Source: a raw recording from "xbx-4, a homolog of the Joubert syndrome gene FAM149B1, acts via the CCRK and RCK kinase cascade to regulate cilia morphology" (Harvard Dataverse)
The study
The authors filmed GFP-tagged XBX-4 in sensory cilia of live C. elegans, in AWA, amphid (head) and phasmid (tail) neurons, in wild type and in mutants for dyf-18, which encodes the worm's CCRK kinase. The movies were collected to make kymographs and measure particle velocities. All recordings were deposited, including those filed as not moving or discarded, so movement should not be assumed here.

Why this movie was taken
It is one of several wild-type phasmid recordings. It shows a live worm's tail; grey is XBX-4::GFP, expressed from the xbx-4 promoter (promoter and tag order inferred from the file name). Dendrites and tissue autofluorescence may also appear. Single plane, one channel (488 nm), one panel; 361 frames about 0.301 s apart, 0 to 108.3 s; 512 x 512 px, 0.133 µm per pixel (field about 68 µm). No stimulus is recorded; age, immobilisation and body orientation are unknown. Light smoothing, fixed contrast with gamma 0.5 (bright spots may clip), no bleach correction. The stack was probably motion-aligned, so shifting black edges and whole-image jumps or rotations can be artefacts.

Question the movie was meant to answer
Where is XBX-4::GFP in wild-type phasmid cilia, and does any of the signal move along them, and if so how fast?

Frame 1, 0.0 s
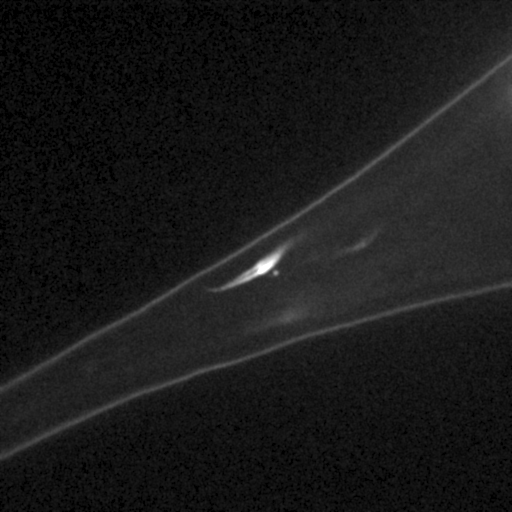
The phasmids are paired sensory organs in the worm's tail. On each side, two neurons, PHA and PHB, send dendrites backward, and each dendrite ends in a cilium that reaches a pore in the cuticle formed by glial cells. Cilia make no protein of their own, so kinesin-II and OSM-3 carry cargo to the tip on intraflagellar transport (IFT) trains and dynein-2 brings it back. In other C. elegans studies these trains move at roughly 0.5 to 1.5 µm/s, or about one to four pixels per frame here. The test is whether XBX-4, which is being compared with and without the kinase DYF-18/CCRK, travels this way or stays in place.

At the start, XBX-4::GFP is concentrated in one phasmid bundle. It is strongest at a swelling, probably the ciliary bases or proximal segments, and thins over about 8 µm toward the tail tip, a plausible cilium length. Two strands lie side by side there, probably the PHA and PHB cilia. Weaker signal on the head side probably marks the distal dendrites. The blurred patch across the tail may be the opposite phasmid pair out of focus, while the faint curved process farther forward could be another ciliated neuron, perhaps PQR. XBX-4 therefore appears enriched in or near cilia, but one frame cannot show whether it moves.

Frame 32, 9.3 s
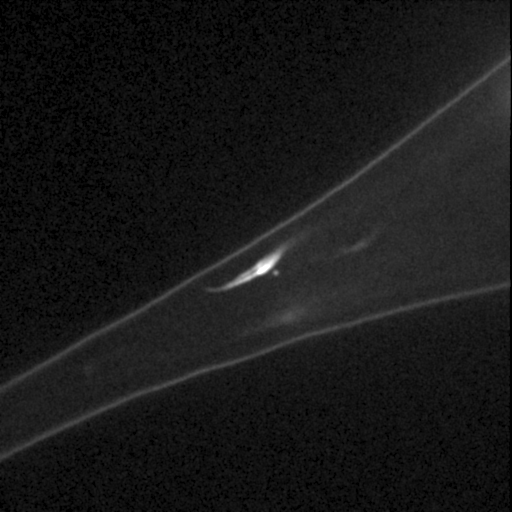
XBX-4 is moving toward the ciliary tips within a steady overall distribution. Frame by frame, small bright patches drift from the probable bases tailward at about 0.7 µm/s. The clearest starts about 3 µm beyond the brightest point at 4 s and is about 2 µm farther along by 9 s. The speed matches wild-type IFT-dynein riding anterograde trains in the middle segment, about 0.77 µm/s (PMC3112216), so XBX-4 is probably carried by IFT, although no IFT marker is present here. Return movement is not clear, so XBX-4 may come back in dimmer trains or by diffusion.

The pool at the probable bases remains the strongest and the signal still tapers tailward, so the moving fraction is small, with patches standing only some 5–10% above the local signal. Departures next to the base are hidden because that pool is clipped. The small punctum beside the base stays put, which fits a vesicle or granule rather than a train. The dendrite side and the punctum dim slightly, more likely bleaching or a slight focus change than redistribution.

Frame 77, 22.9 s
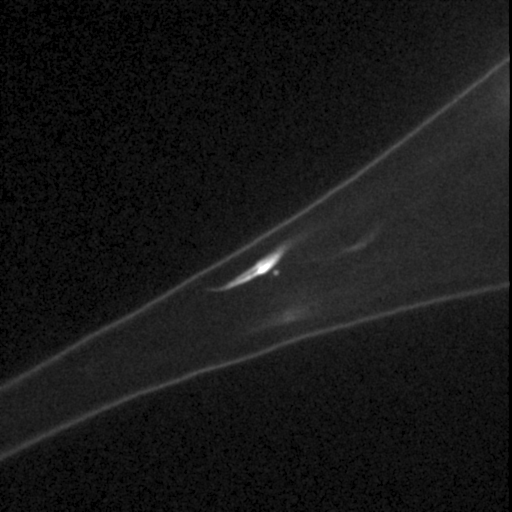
XBX-4 keeps being carried tipward, though less distinctly than before: patches in the middle of the cilium still drift at about 0.8 µm/s, and one appears about 4 µm beyond the brightest point near 22 s. The arrangement stays the same, with the main pool at the probable ciliary bases, a taper along the cilia and a weak dendrite side. Each train therefore carries little XBX-4 compared with the standing pool, and loss from the base must be balanced by return, by supply from the dendrite, or by both. A brief signal change along much of the cilium near 16 s is too nearly simultaneous to read as return transport and could be a focus flicker.

The punctum beside the base has stayed put for about 23 seconds, which further supports a stationary deposit or vesicle. The two strands look less distinct and the forward process thinner, with a faint thread running toward the phasmid bundle; a slight focal shift probably explains these changes. That thread fits a neurite, but its identity is still uncertain.

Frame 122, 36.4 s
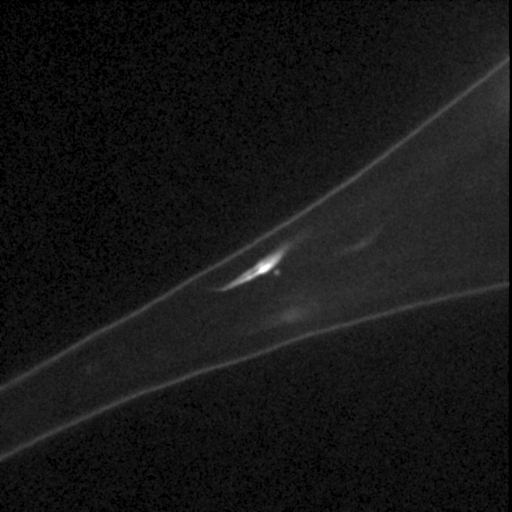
XBX-4 continues to move tipward along the cilia, at about 0.7 µm/s in the middle and about 0.4 µm/s close to the base. One patch runs from roughly 4 to 6.5 µm beyond the brightest point between 22.9 and 25.6 s, and another leaves the base region near 28 s. Slow travel near the base is expected in these neurons: kinesin-2 motors cross the transition zone slowly in PHA and PHB and speed up beyond it (PMC11043347).

The structures dim unequally. The dendrite side and the punctum lose about a fifth to a quarter of their signal, much of it in a step near 31–34 s, whereas the middle of the cilium loses about an eighth and the tissue less. Bleaching alone should be more even, so a small focal change probably adds to it, and the tip shows no gain that would suggest XBX-4 emptying from the base. Because the whole field is illuminated, this dimming cannot reveal how quickly XBX-4 exchanges at the base, as a locally bleached spot could. The punctum remains in place, and the thin thread near the forward process has almost faded from view, leaving its identity unresolved.

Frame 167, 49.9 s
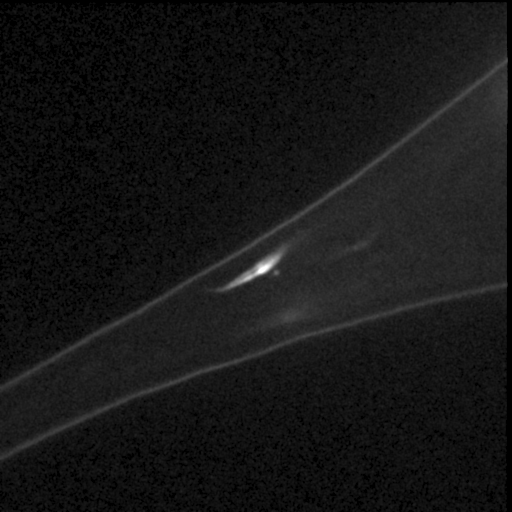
XBX-4 still moves tipward in the middle of the cilia at about 0.8 µm/s, but the movement is faint in this interval and no single patch stands out for long. Close to the base the signal rises and falls almost together along the cilium, which fits small focus changes better than transport, so no direction can be assigned there. Weak visible traffic need not mean that IFT has slowed, because trains may simply carry less fluorescent XBX-4 or lie slightly out of focus.

The pool at the probable ciliary bases still dominates, and neither end gains signal at the other's expense. Much of the visible XBX-4 therefore seems to be retained at the base or replaced as it leaves, perhaps by binding near the basal body or transition zone, which this single channel cannot identify. The punctum beside the base remains fixed, and the forward process is fainter and varies slightly, more consistent with focus and bleaching than transport. The blurred patch persists at nearly the same level along the tail and extends tailward like the sharp bundle, supporting its reading as the opposite phasmid pair, although defocus prevents confirmation.

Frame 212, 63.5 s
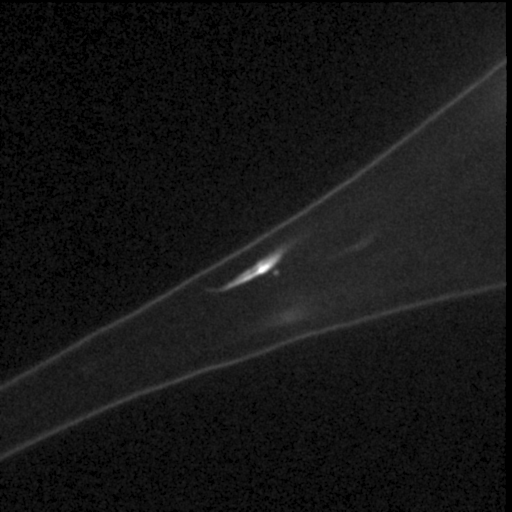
XBX-4 is again visibly carried away from the base. Several patches leave the base region one after another at about 0.4–0.5 µm/s, and movement in the middle of the cilium is nearer 0.8 µm/s. One patch travels from about 2 to 5 µm beyond the brightest point between 53.5 and 60 s. The faster movement farther out would fit kinesin-II giving way to OSM-3 beyond the transition zone, but the motors are not labelled. The main pool stays brightest and dims little, so this outflow is small or balanced by resupply.

The faint distal end is slightly clearer and bends toward the nearby cuticle, as expected if the cilia are heading for the phasmid pore, although the pore is not labelled. On the head side, signal continues for about 3–4 µm beyond the peak before fading into the probable dendrites, without the tipward movement seen in the cilia. XBX-4 may therefore also occupy the swollen dendrite endings, or the two ciliary bases may be staggered; without a transition-zone marker, the peak cannot be assigned precisely. The neighbouring punctum stays put, and the forward process varies only slightly, probably with focus.

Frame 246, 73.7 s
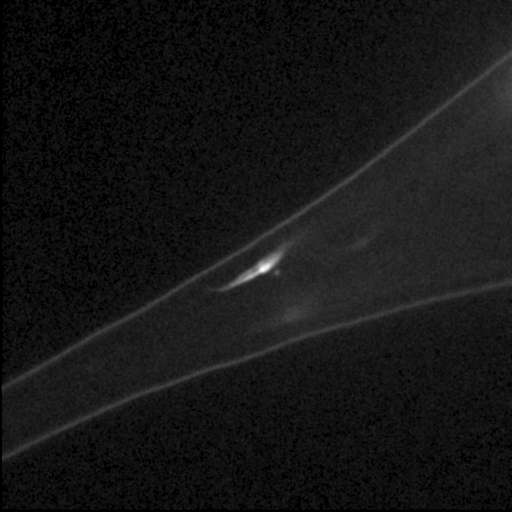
XBX-4 transport is harder to read in these ten seconds. Patches still drift tipward near the base and in the middle of the cilium, but no single speed holds along the whole length and no patch can be followed for long. The worm's own movement probably obscures part of it. The pool at the probable ciliary bases stays dominant, the strands taper tailward without a new accumulation at the tip, and the punctum is still fixed beside the base.

The late change is probably the worm itself shifting by about 1 µm within some 2 s. The newly exposed image edge suggests that the stack was realigned, while the cilia, punctum and cuticle kept their relative positions. The base, dendrite side, distal bend and punctum all dim over the interval, and the forward process and dendrite side look more diffuse at the end, so a small change in depth probably accompanied the shift. A hazy glow toward the head becomes more visible as more tissue enters the field; it could be an out-of-focus neuronal cell body or gut autofluorescence, and is not evidence of XBX-4 arriving there.

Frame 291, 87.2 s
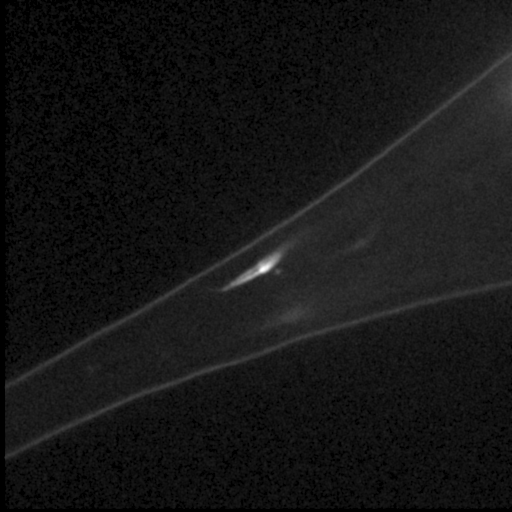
XBX-4 traffic toward the tips is at its clearest so far: patches leave the base region at about 0.5 µm/s and cross the middle of the cilium at about 0.7–0.8 µm/s. From 82 s one train-like patch can be followed from about 3.5 µm beyond the brightest point to nearly 6 µm by 87 s. Its speed is in the range of IFT driven by kinesin-II and OSM-3, so XBX-4 is probably a passenger on anterograde trains or a part of them. No matching return stream is clear; returning trains as bright as the outgoing ones should have been visible, so XBX-4 may come back in dimmer trains or by diffusion.

The main pool and taper are unchanged, so the trains move a minority of the protein. The punctum beside the base is dim but fixed. The thin distal bend is faint at the end, but it was brighter at 78–82 s, and nothing can be followed from it back to the base, so this is not evidence of retrograde XBX-4. The blurred patch across the tail becomes slightly more compact and elongated, and the forward process a little better defined, so a small tilt or depth change in the worm is likely. The very faint spot farther toward the tail tip is probably a granule or autofluorescence, with no sign that it came from the cilia.

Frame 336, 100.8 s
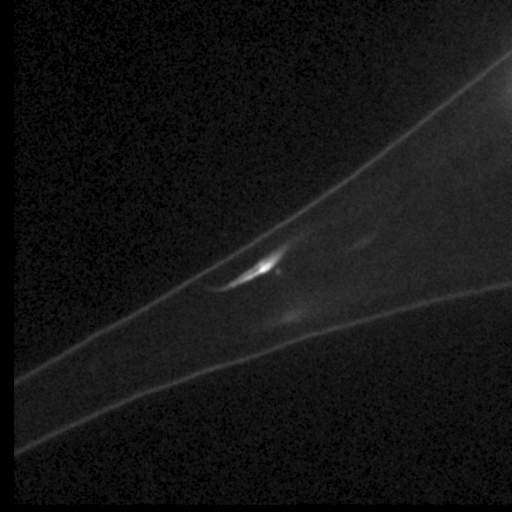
XBX-4 continues to travel along the cilia, and some of it probably reaches the tip. The train-like patch already in the outer cilium at 87 s moves on to nearly 8 µm beyond the brightest point by about 90 s. The thin distal bend brightens by about half as it arrives. Delivery by IFT can account for this, but the bend has come and gone before and dims again near 96 s and 99 s, so tilt through focus may contribute. The bend brightens here in episodes rather than filling steadily. A second patch leaves the base region near 93 s and is about 4 µm out by 99 s, at roughly 0.5 µm/s, while the dominant pool at the probable bases shows no measurable loss, as expected if each train takes little.

A small change in depth also occurs. The forward process becomes shorter and crisper, the blurred patch across the tail slowly brightens, and the worm shifts by about another micrometre near 92 s, largely compensated by alignment. The punctum stays beside the base. The faint spot farther toward the tail tip is barely above background and stays in place as it dims, as a granule leaving focus or bleaching would.

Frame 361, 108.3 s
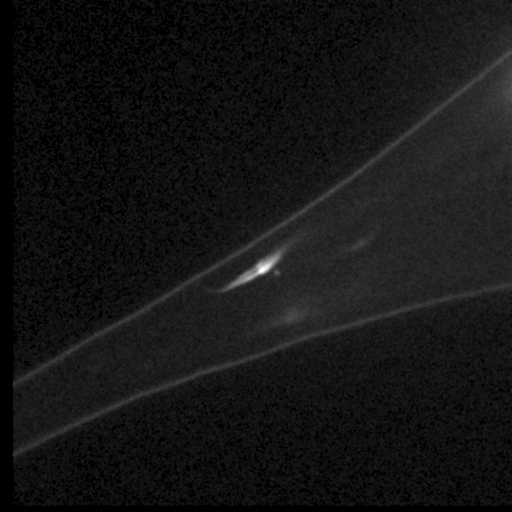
XBX-4 ends the recording in the distribution it started with, its dominant pool at the probable ciliary bases and a weaker signal along two tapering strands, and it is still moving tipward. Movement persists in the middle of the cilium at about 0.8 µm/s, although nothing distinct leaves the base in these last seven seconds. The distal bend brightens until about 103 s and then dims. That could follow the arrival of XBX-4 from earlier trains or another tilt through focus. The base, dendrite side, punctum and blurred patch all regain a little signal together, which favours focus over protein import. The punctum is still fixed.

Over 108 seconds, then, XBX-4 combines a large standing pool near the base with a small fraction that travels to the tip at about 0.7 µm/s, slower near the base. A constant pattern therefore reflects retention, turnover in balance, or both, and bleaching recovery would be needed to separate these. How XBX-4 returns, and whether its transport needs DYF-18, remain open.

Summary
In the worm's tail, PHA and PHB dendrites end in cilia that depend on IFT, because cilia make no protein of their own. XBX-4::GFP is concentrated in one phasmid bundle. Its brightest pool lies at the probable ciliary bases, with weaker signal along two strands that taper over about 8 µm toward the tail tip and fading signal on the probable dendrite side. This arrangement persists from 0 to 108.3 s. Within it, a small fraction moves. Patches 5–10% brighter than their surroundings travel from base to tip, most clearly at 4–9, 22–26, 54–60 and 82–99 s. A patch in the outer cilium at 87 s reaches the distal bend at about 90 s, as the bend brightens.

Dimming is uneven. The dendrite side, punctum and bend lose more than half their signal, the strands and tissue about a third, so focus changes add to bleaching. The worm also shifts by roughly a micrometre near 73 s and again near 92 s.

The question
The movie answers both parts. XBX-4 is enriched at the probable ciliary bases and present at lower levels along the cilia to the tip. Calling the peak the base is inferred from shape, since no transition-zone marker is present.

Some of the XBX-4 moves, and it moves anterogradely. Over the whole movie the speed is about 0.7 µm/s, falling to about 0.4–0.5 µm/s close to the base. Both strands show it, although they lie too close together to be fully independent. The cuticle, the blurred opposite bundle and the dendrite side show no comparable tipward stream. The speed fits anterograde IFT in the middle segment (about 0.77 µm/s for wild-type IFT-dynein, PMC3112216) and the slow passage through the transition zone in these same neurons (PMC11043347). Transport on IFT trains is therefore the likely cause, though no IFT protein is labelled. Retrograde movement is not established here. Returning trains as bright as the outgoing ones should have been detected, but dimmer ones or diffusion would escape. In another wild-type recording of the set (203), signal moves tipward at about 0.6 µm/s and also baseward at about 0.8–1.2 µm/s, whereas two others (224, 231) show little or no clear traffic. One dyf-18 recording (183) has misshapen endings and no convincing directed movement, too little to conclude that DYF-18 is needed.

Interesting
First, XBX-4 moves slowly near the base and faster beyond it. This could be kinesin-II handing trains to OSM-3, or crowding in the transition zone. I am confident of the direction and the approximate speed, less so of the change in speed. Imaging XBX-4 with an IFT protein in osm-3 and kinesin-II mutants would test it.

Second, XBX-4 continues about 3–4 µm headward of the peak, without the tipward movement seen in the cilia. It may occupy the swollen dendrite endings as well as the cilia, which other wild-type recordings with XBX-4 far along the dendrites support, or the PHA and PHB bases may be staggered. A transition-zone marker such as MKS-5 and a marker for a single neuron would separate these.

Third, the large basal pool barely changes while trains leave it. XBX-4 may be anchored there or constantly resupplied from the dendrite and by return from the cilium. Locally bleaching the base and watching recovery would tell.

A punctum about 2 µm beside the peak stays put for 108 s and dims, so it is unlikely to be a train. It could be a vesicle, a protein deposit, an autofluorescent granule or part of another ciliated ending, and my confidence in its identity is low.

